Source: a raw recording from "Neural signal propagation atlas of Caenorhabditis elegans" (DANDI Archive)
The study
The authors stimulate single head neurons of immobilized, awake C. elegans, usually about every 30 s, with a cell-sized two-photon spot while imaging calcium across the head, to measure how activity passes between neurons and compare this with the anatomical wiring.

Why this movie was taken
It is one excerpt from one of many recordings collected to build the atlas, not chosen for what it shows. Young adult, wild-type background (AML462); neurons express nuclear GCaMP6s (brighter = more calcium) and the light-activated actuator GUR-3/PRDX-2. Left: fluorescence; small spots are neuronal nuclei, much larger blobs probably not neurons. Right: dF/F against the first 7 s, orange up, blue down, saturating at ±98%, each frame averaged with the one before. A ring marks the laser's aim from 3 s before each pulse, red during it. Pulses: IL1VR, 7.6 to 8.1 s; an unidentified neuron, 38.4 to 38.9 s. Each frame is a maximum projection of about 25 planes, 2 volumes/s, 0 to 58.99 s. No motion or bleaching correction: movement gives paired orange and blue edges, and a flash only during a pulse can be laser artefact. Depth is lost; scale not recorded; picture may be rotated or mirrored.

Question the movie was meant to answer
Does calcium change in the targeted neuron or in other neurons after each pulse, and if so where, when and in which direction?

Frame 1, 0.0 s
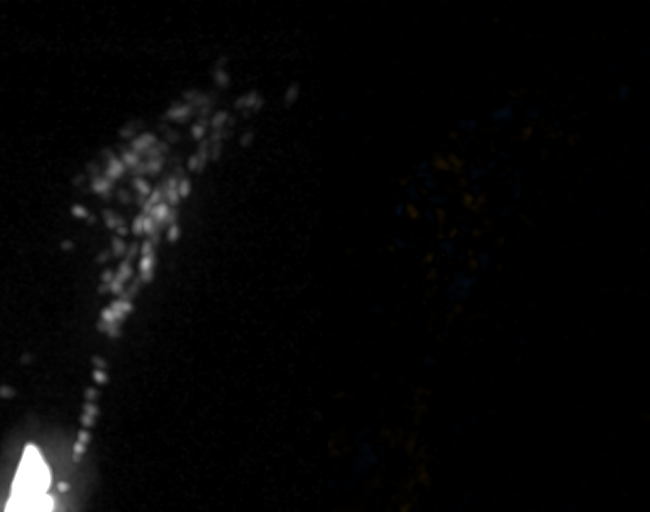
The head nervous system of an awake, immobilized *C. elegans* is on view, with each small spot the nucleus of one neuron reporting its calcium through GCaMP6s. The crowded nuclei are the head ganglia, whose neurites meet in the nerve ring, a neuropil this nuclear label leaves dark. The single-file nuclei trailing away from them are probably ventral cord motor neurons, which would put the nose at the opposite, tapering end. The large saturated body beside the cord is probably not neuronal, perhaps gut.

Most worm neurons are known to signal with graded voltage, passed on by chemical synapses, gap junctions and neuropeptides. Depolarization opens calcium channels, and the rise reaches the nucleus somewhat blurred in time. The first pulse will drive GUR-3/PRDX-2 in IL1VR, an inner labial sensory neuron that in other work senses touch at the nose and contacts head motor neurons. The test is whether IL1VR, and then its partners, gain or lose calcium.

For now the network is unstimulated and near baseline: dF/F is faint, with scattered small rises and falls that could be spontaneous activity, noise or slight motion. Nuclei differ in brightness, but expression and depth contribute as much as calcium may, so only change within a cell is informative.

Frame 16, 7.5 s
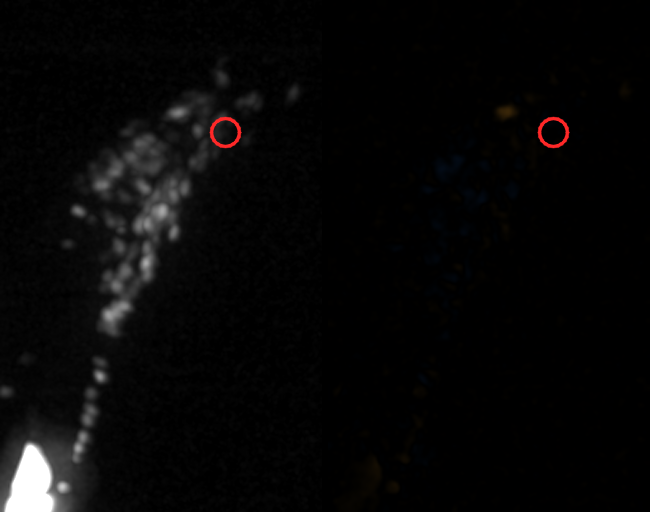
One neuron in the anterior head, a short distance from IL1VR, has raised its calcium on its own before the stimulus. Its nucleus was steady until about 4.5 s, brightened by about 60% by 6 s, and is still elevated now. It looked slightly low earlier only because the 7 s reference includes its own rise. The gain fills one nucleus with no matching loss beside it, and the head hardly moves, so movement is an unlikely cause. It also precedes the 7.6 s pulse, so it cannot be a response to it. Spontaneous depolarization is probable, through intrinsic activity or input from partners, which is expected in an awake animal. Any later climb in this cell must be judged against a rise already underway.

IL1VR shows no calcium change as its pulse begins. Even if GUR-3/PRDX-2 is activated promptly, depolarization, calcium entry and GCaMP6s binding still have to follow. The weak, scattered dips among more posterior ganglion nuclei are about as small as earlier flicker, so the rest of the network remains near baseline.

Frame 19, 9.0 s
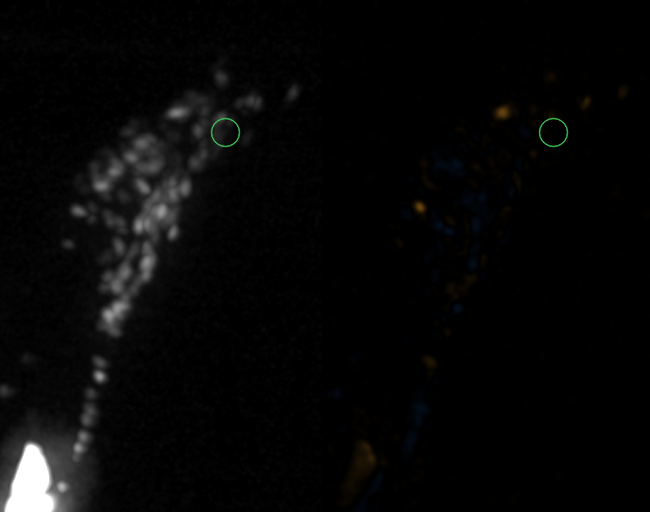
The clearest change after the IL1VR pulse is in a different cell: a dim neuron at the ganglion's far edge, well away from IL1VR. Its raw fluorescence about doubles at 8.0 s and reaches five to six times its resting level by 9.0 s. The tissue moves by only a small fraction of a nucleus at this time, so the weak loss beside it cannot explain so large a gain. The light has also ended, so laser artefact is unlikely. This is therefore a real calcium rise, starting within about half a second of the pulse. The timing fits synaptic or gap-junctional drive, perhaps through intermediate neurons, but a single coincident spontaneous event remains possible.

IL1VR itself shows no sustained rise in the first second. The weak signal at its position appears during the pulse, along with a fainter lift across the background, and is gone by 9.0 s. GCaMP6s decays too slowly to explain that loss easily, so laser light is the likelier source. The actuator may have depolarized IL1VR too little for detectable nuclear calcium, or the response may still be building.

Two nuclei toward the nose also gain modestly by 9.0 s, in place. The nose-tip one was already creeping up before the pulse. The anterior neuron that rose before the pulse stays high, continuing its earlier activity.

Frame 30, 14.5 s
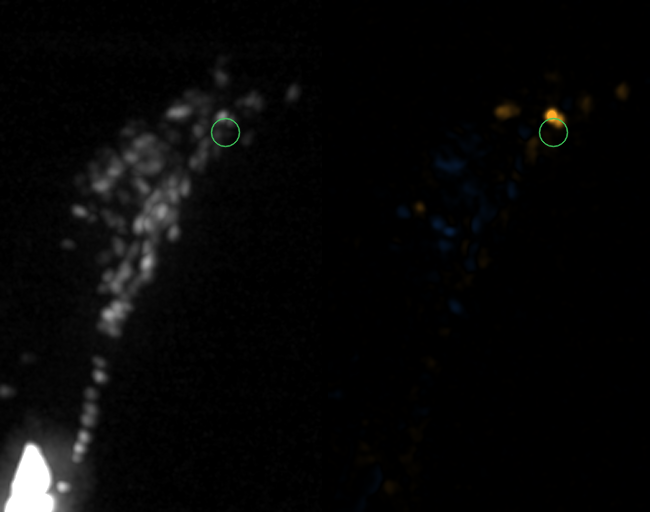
A neuron right beside the IL1VR target now has a strong, sustained calcium rise: faint at 10.0 s, clear by 11.0 s and about four times its resting brightness from 12 s on. A touching spot, probably a second nucleus, follows from about 12 s and has levelled off by 13 to 14 s. Both gains outlast the pulse by seconds with no comparable loss beside them, so laser artefact and movement are poor explanations.

The onset, over two seconds after the pulse, fits gradual calcium build-up after GUR-3/PRDX-2 activation, or relay through synapses, gap junctions or peptides. The aim point itself stays near baseline, so whether one of these cells is IL1VR, slightly off the mark, or both are neighbours is unresolved. Direct excitation by stray light, or coincidental activity, also remains possible. Two nuclei toward the nose gain as well: one peaks near 11 s, about a quarter above rest, and the nose-tip one near 13 s, at least half above rest. The weaker rise and the earlier creep make them less certain responses.

The far-edge neuron peaks and then declines by 14.5 s, as a calcium transient should. Among posterior ganglion nuclei, most are little changed, but two have lost about 40 to 45% of their signal, too selectively for uniform bleaching. One was falling from the start; the other fell mainly from about 8 s, so inhibition is possible but not shown.

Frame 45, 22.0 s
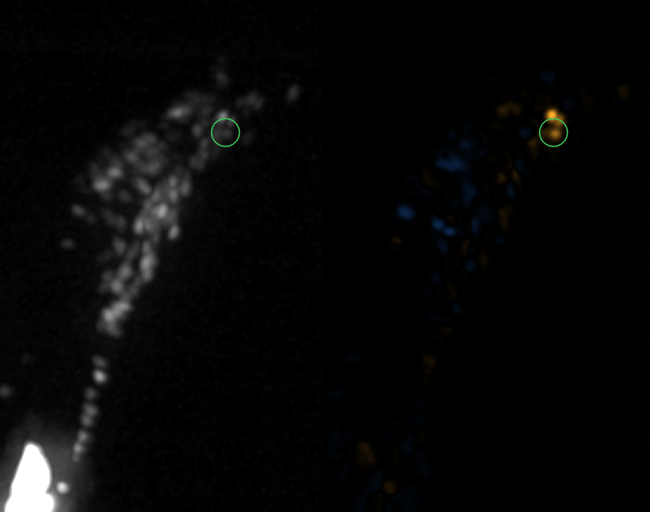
A third nucleus, at the IL1VR aim point itself, now gains calcium: only a trace by 16 to 17 s, distinct by 19.5 s and still climbing at 22.0 s. If this is IL1VR, the rise comes about ten seconds after its pulse, late for simple direct drive. Slow build-up downstream of GUR-3/PRDX-2, recurrent or gap-junctional input from the active neighbours, or spontaneous activity could each explain it. The adjacent neuron stays strongly elevated but is easing off, and its touching partner is fading. The head shifts by far less than the spacing between these spots, so the staggered timing suggests separate cells rather than one moving nucleus, though overlap in depth remains possible.

The far-edge neuron is back near baseline by about 18 s, completing a transient of roughly ten seconds, and the anterior neuron that rose before the pulse is weakening by 22.0 s. A few neurons lose calcium signal selectively: three ganglion nuclei are now about half as bright as at the start, one of them falling only since about 12 s, and a nose-end nucleus has fallen from about 15 s. Most neighbours are nearly unchanged, so bleaching is not the main cause. Falling tonic activity or inhibition is likelier, and nothing here separates the two.

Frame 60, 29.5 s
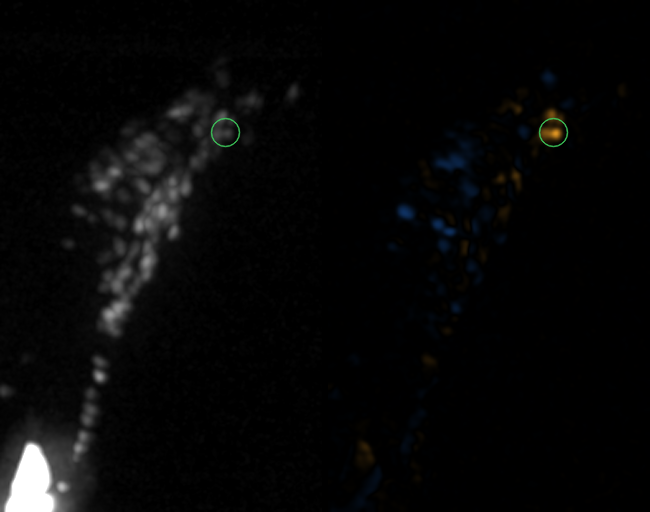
The largest relative calcium gain is now in the neuron at the IL1VR aim point, while the neighbour that rose first continues to fall. The aim-point nucleus levelled off by about 24 to 25 s, some sixteen seconds after its pulse, at about four to five times its dim resting brightness, and has held there. A spot touching it on the ganglion side, probably another nucleus, gains faintly from about 19 s and clearly from 26 s. The first neuron fades gradually to a moderate level, and its original partner is mostly back toward baseline.

The spots change strength in place rather than sliding, which favours separate cells active in turn, although overlap in depth could contribute. If the aim-point cell is IL1VR, a rise this slow suggests prolonged drive, perhaps lasting actuator signalling, peptides or mutual excitation, but spontaneous activity remains possible. The first neuron's decline outlasts typical GCaMP6s decay, so its calcium is probably falling slowly too.

The losses remain concentrated in a few cells. Three ganglion neurons and one at the nose end are down by about half or more, whereas the typical ganglion nucleus has lost only a few percent. Bleaching should dim the cells more evenly, so waning activity or inhibition in these particular neurons fits better.

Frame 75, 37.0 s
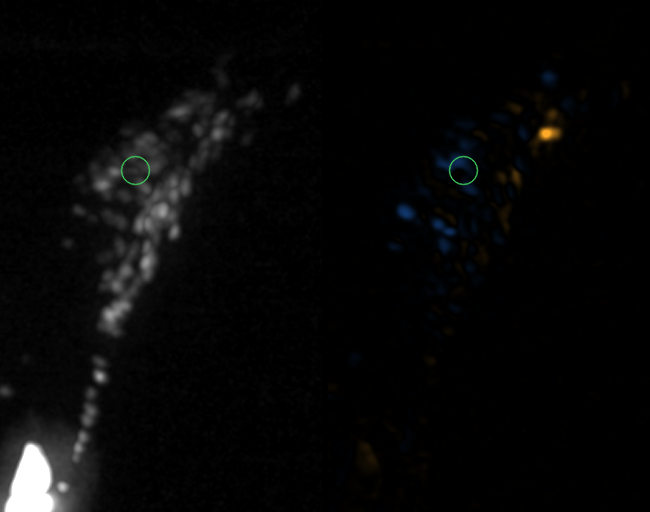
Calcium activity near the IL1VR aim point is passing to the third strong cell in turn. The neuron touching the aim-point cell on its ganglion side matches it by about 31 to 32 s, overtakes it by 34.5 s and reaches the display limit at 37.0 s. The aim-point neuron eases to a moderate level, and the first responder is now only weakly above baseline. Surrounding gains and losses hold their positions, so a whole-head shift is unlikely, though overlap in depth could mimic part of this exchange.

Mutual excitation or peptide signalling could produce such slow, staggered activity. At over 20 s after the pulse, however, spontaneous activity is at least as plausible, and direct drive of this latest cell is unlikely.

The laser is now aimed at the second target, in a part of the ganglion where several neurons have lost signal. The target nucleus has itself dimmed by about a third since the start and has been steady at that level since about 20 s. A nucleus at the edge of the aim point is about half as bright as it began. Those lowered levels, not the first seconds, are the proper baseline for judging the 38.4 s pulse. Because the IL1VR-side neuron is climbing already, its rise cannot be a response to that pulse.

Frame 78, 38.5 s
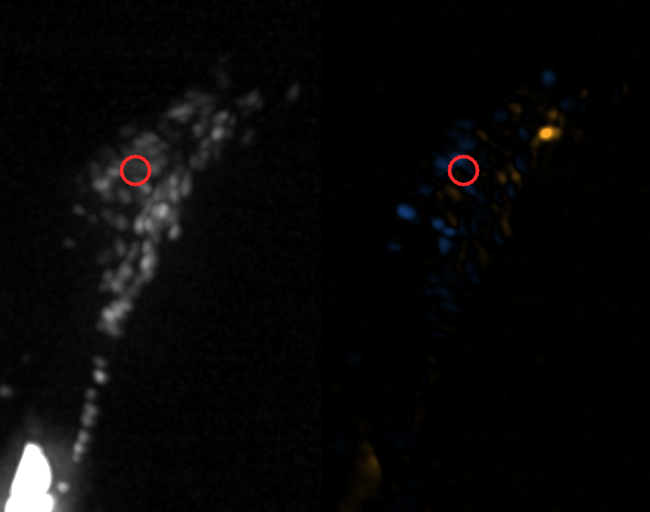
The second target neuron begins to brighten as its pulse starts. At 38.5 s its nucleus is about 20% above the steady level of the previous seconds. It still looks near baseline only because it had lost a third of its signal earlier, and the comparison is with the opening 7 s. This first step could be early calcium entry after GUR-3/PRDX-2 activation, but the pulse also lifts the background slightly, so some of it may be laser light. What happens after the light ends will decide. A few weak gains just posterior to the target are also new in this frame, and scattered light explains them as well as fast excitation would. Small changes along the cord and large body come and go, which favours some motion there.

The neuron on the ganglion side of the IL1VR aim point holds its high calcium and broadens a little at the display limit, while the aim-point neuron keeps easing. This activity was already underway before the pulse, and so forms part of the baseline for judging the second response. The persistently low ganglion neurons farther from the target are unchanged.

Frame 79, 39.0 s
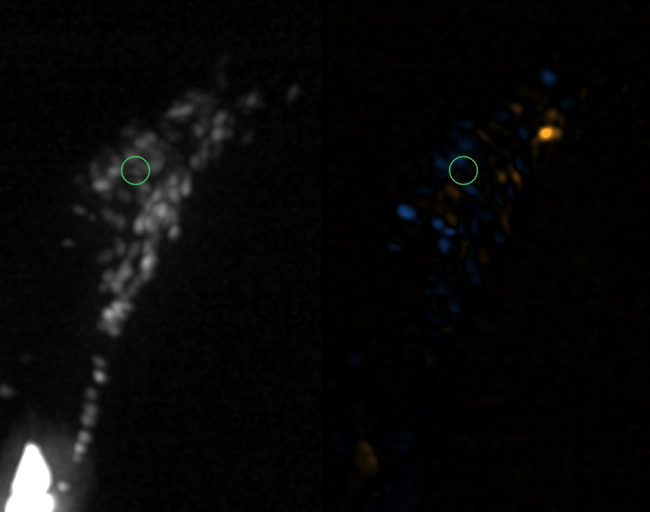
The second target neuron is now about 30% brighter than just before its pulse, as the half-second of light ends. The gain sits in the target nucleus, which had been flat for the previous eighteen seconds, so a small evoked calcium rise is a reasonable reading. Laser light reaches this frame too, as the slightly lifted background shows, so it may supply part of the gain. The change is hidden when the cell is compared with the opening seconds, because it only begins to recover signal it had lost.

The weak gains in nuclei just posterior to the target persist at about the same strength. Because each frame is averaged with the one before, that persistence cannot yet exclude laser light. The neuron on the ganglion side of the IL1VR aim point keeps its high calcium and the low neurons away from the target stay low, so the pulse has not visibly altered activity already underway. Any response so far is confined to the target's immediate surroundings.

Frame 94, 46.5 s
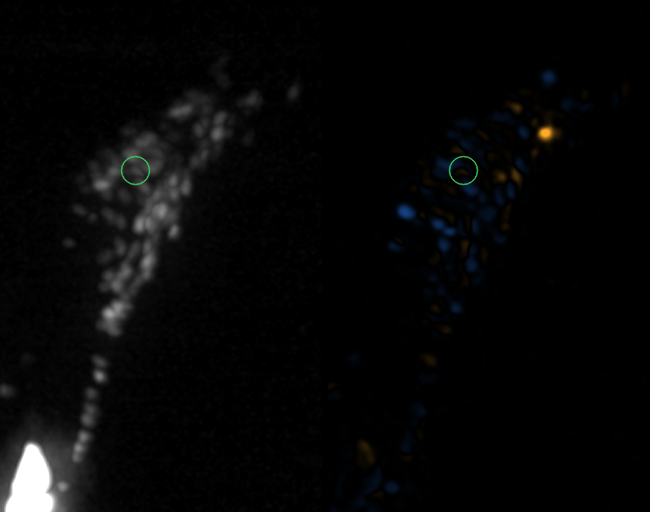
The second target neuron has responded: its calcium signal has climbed since the pulse and is now about half again as bright as just before it. It stays raised after the light ends, is up by a third at 40 to 42 s and reaches its plateau near 44 to 46 s, so laser light cannot explain it. The tissue beside it holds still to within a small fraction of a nucleus. Judged against the opening seconds the cell seems only to return to baseline, with a faint crescent of gain. That impression comes from its earlier loss of signal. A nucleus touching the aim point also rises, from about 40 s, to about half above its pre-pulse level. Slow build-up after GUR-3/PRDX-2 activation fits the target. Stray light, a connection between the cells or overlap in depth could explain the second. No other ganglion neuron gains comparably in this interval, which argues for the pulse as the cause, though one trial cannot exclude a spontaneous upturn.

The faint gain just posterior to the target and the diffuse background lift at 39.0 s are gone by 40.0 s, so laser light probably explains them. The strong neuron near IL1VR keeps its high calcium, with a small dip near the end, while the aim-point neuron and first responder fade almost to baseline. This sequence shows no visible effect of the second pulse. Most low neurons stay low, and another ganglion nucleus starts to lose signal from about 41 s.

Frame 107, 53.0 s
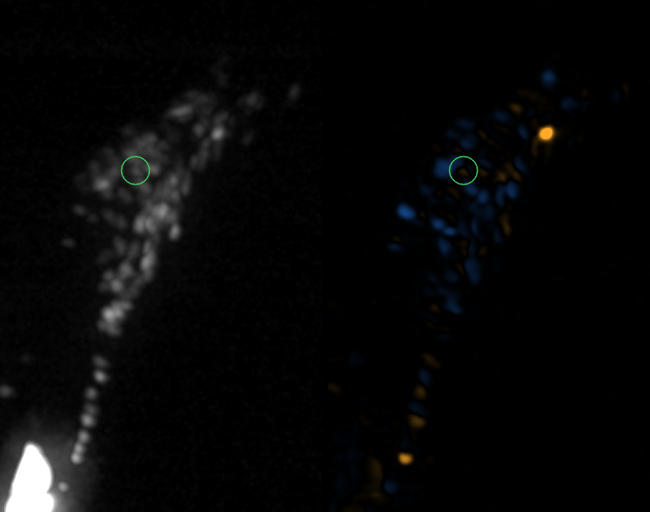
The last motor neuron of the visible cord row, if that is what it is, is gaining calcium: its raw brightness has nearly doubled between about 49 and 53.0 s. It weakens briefly near 51 s, when slight body movement also makes the large body's edge flicker, but the climb resumes and the nucleus has not moved. A shift alone would not double it, so this is probably a real rise. Smaller gains and losses along the rest of the cord are less certain.

The second target neuron holds the level it reached after its pulse, about half above its pre-pulse signal, while the nucleus touching the aim point peaks near 45 to 48 s and is now starting to fall. Their separate time courses suggest two cells. The strong neuron beside the IL1VR aim point resumes its slow climb after a dip of about 15% near 46 s. Re-excitation within an active local circuit is possible, but so is spontaneous activity, and nothing ties it to the second pulse.

At least four other ganglion neurons dim by 20 to 35% in this interval while most change little. That is too selective for bleaching alone and points to falling activity or inhibition in particular cells.

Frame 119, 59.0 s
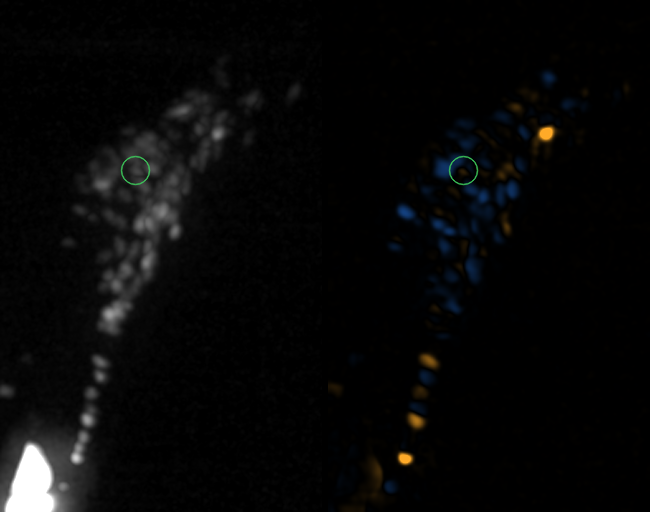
Some ventral cord motor neurons are gaining calcium as the recording ends, and others are losing it. The last nucleus of the row is now well over twice its starting brightness, and one midway and the most anterior one have roughly doubled, the anterior one mostly since 54 s. A nucleus between them has lost about a quarter of its signal since about 48 s, and one lying beyond the row, beside the large body, has dimmed too. The cells change in place, and the small body movement that continues is too slight to do this. In other work, B-class motor neurons belong to a forward circuit and A-class to a backward one, with mutual inhibition between the two, and some A-class cells are sporadically active even in glued worms (PMC5780044). A spontaneous switch in motor state is therefore possible, but these cells are not identified.

The same ganglion neurons that began dimming earlier continue to fall, which could belong to such a switch. The neuron beside the IL1VR aim point sustains its high calcium at the display limit, hiding any further climb there, though its raw brightness still edges up. The second target remains about half above its pre-pulse level twenty seconds after the light, while the nucleus touching it declines. Both the activity around IL1VR and this rise at the second target are candidate evoked responses, and one trial of each cannot separate them from spontaneous activity.

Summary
Worm head neurons exchange largely graded signals through synapses, gap junctions and neuropeptides; nuclear GCaMP6s reports the resulting calcium with some delay. An anterior neuron raised its calcium spontaneously by 6 s, before any stimulus. With the 7.6 s pulse, a far-edge neuron brightened five- to sixfold in a transient of about ten seconds. Beside the IL1VR aim point, one neuron rose from 10 to 12 s and a touching partner followed. A neuron at the aim point climbed from about 16 to 24 s, then its ganglion-side neighbour took over by 34.5 s and stayed high to the end. Such staggering could reflect slow actuator signalling, mutual excitation or spontaneous activity. After the 38.4 s pulse the second target rose by about half from its lowered pre-pulse level, and a touching nucleus rose too. A few ganglion neurons lost half or more of their signal while most lost little, so falling activity or inhibition is likelier than bleaching. From about 49 s, some nuclei in the cord, probably motor neurons, gained calcium while others lost it.

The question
Probably yes, for both pulses. After the IL1VR pulse, calcium rose first in the far-edge neuron (from 8.0 s), then beside the target (about 2.5 s after the pulse, saturating the display by 12 s), and at the aim point itself only about ten seconds after. Small gains toward the nose are less certain. After the second pulse, the target was up by about a third at 40 to 42 s and by half at 44 to 46 s, with its touching neighbour close behind; no other ganglion neuron gained comparably. That rise is nearly invisible against the first 7 s because the cell had dimmed by a third before the pulse. These gains outlast the light and are not movement, but cell identity, stray excitation and coincidence remain open with one trial each. Some neurons decreased after each pulse, but similar selective losses ran at other times, so no decrease can be tied to a pulse. The late cord activity, over 10 s after the second pulse, is not time-locked to it.

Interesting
First, activity near IL1VR passed between adjacent nuclei over about 25 s, which could mean slow mutual excitation or peptide signalling. In another animal of this dataset (rec_16073244, an L4), an IL1VR pulse gave a flash and then similarly staggered, in-place rises nearby, starting about 3 to 9 s later. I am fairly confident of the sequence, less so that the cells are separate, and unsure of its cause. Repeated and sham pulses with cell identification, then the same in *unc-31* mutants, impaired in dense-core vesicle release (PMC12088594), would test this.

Second, cord nuclei at 59.0 s alternate between rising and falling, and several ganglion neurons dim over the same seconds. Forward and backward motor neuron classes belong to mutually inhibitory circuits (PMC5780044), so this could be a spontaneous switch in motor state. Confidence that the cord changes are real is high, that they are a state switch low to moderate. Class markers and command interneuron recordings would decide.

Third, the slow losses are uneven: a few ganglion nuclei and one at the nose end fall by 50 to 70%, against a median of about 12% by the end. Uniform bleaching would not predict that, so tonic activity is probably falling in those cells. Confidence is moderate; a calcium-insensitive nuclear reference and unstimulated recordings would help.

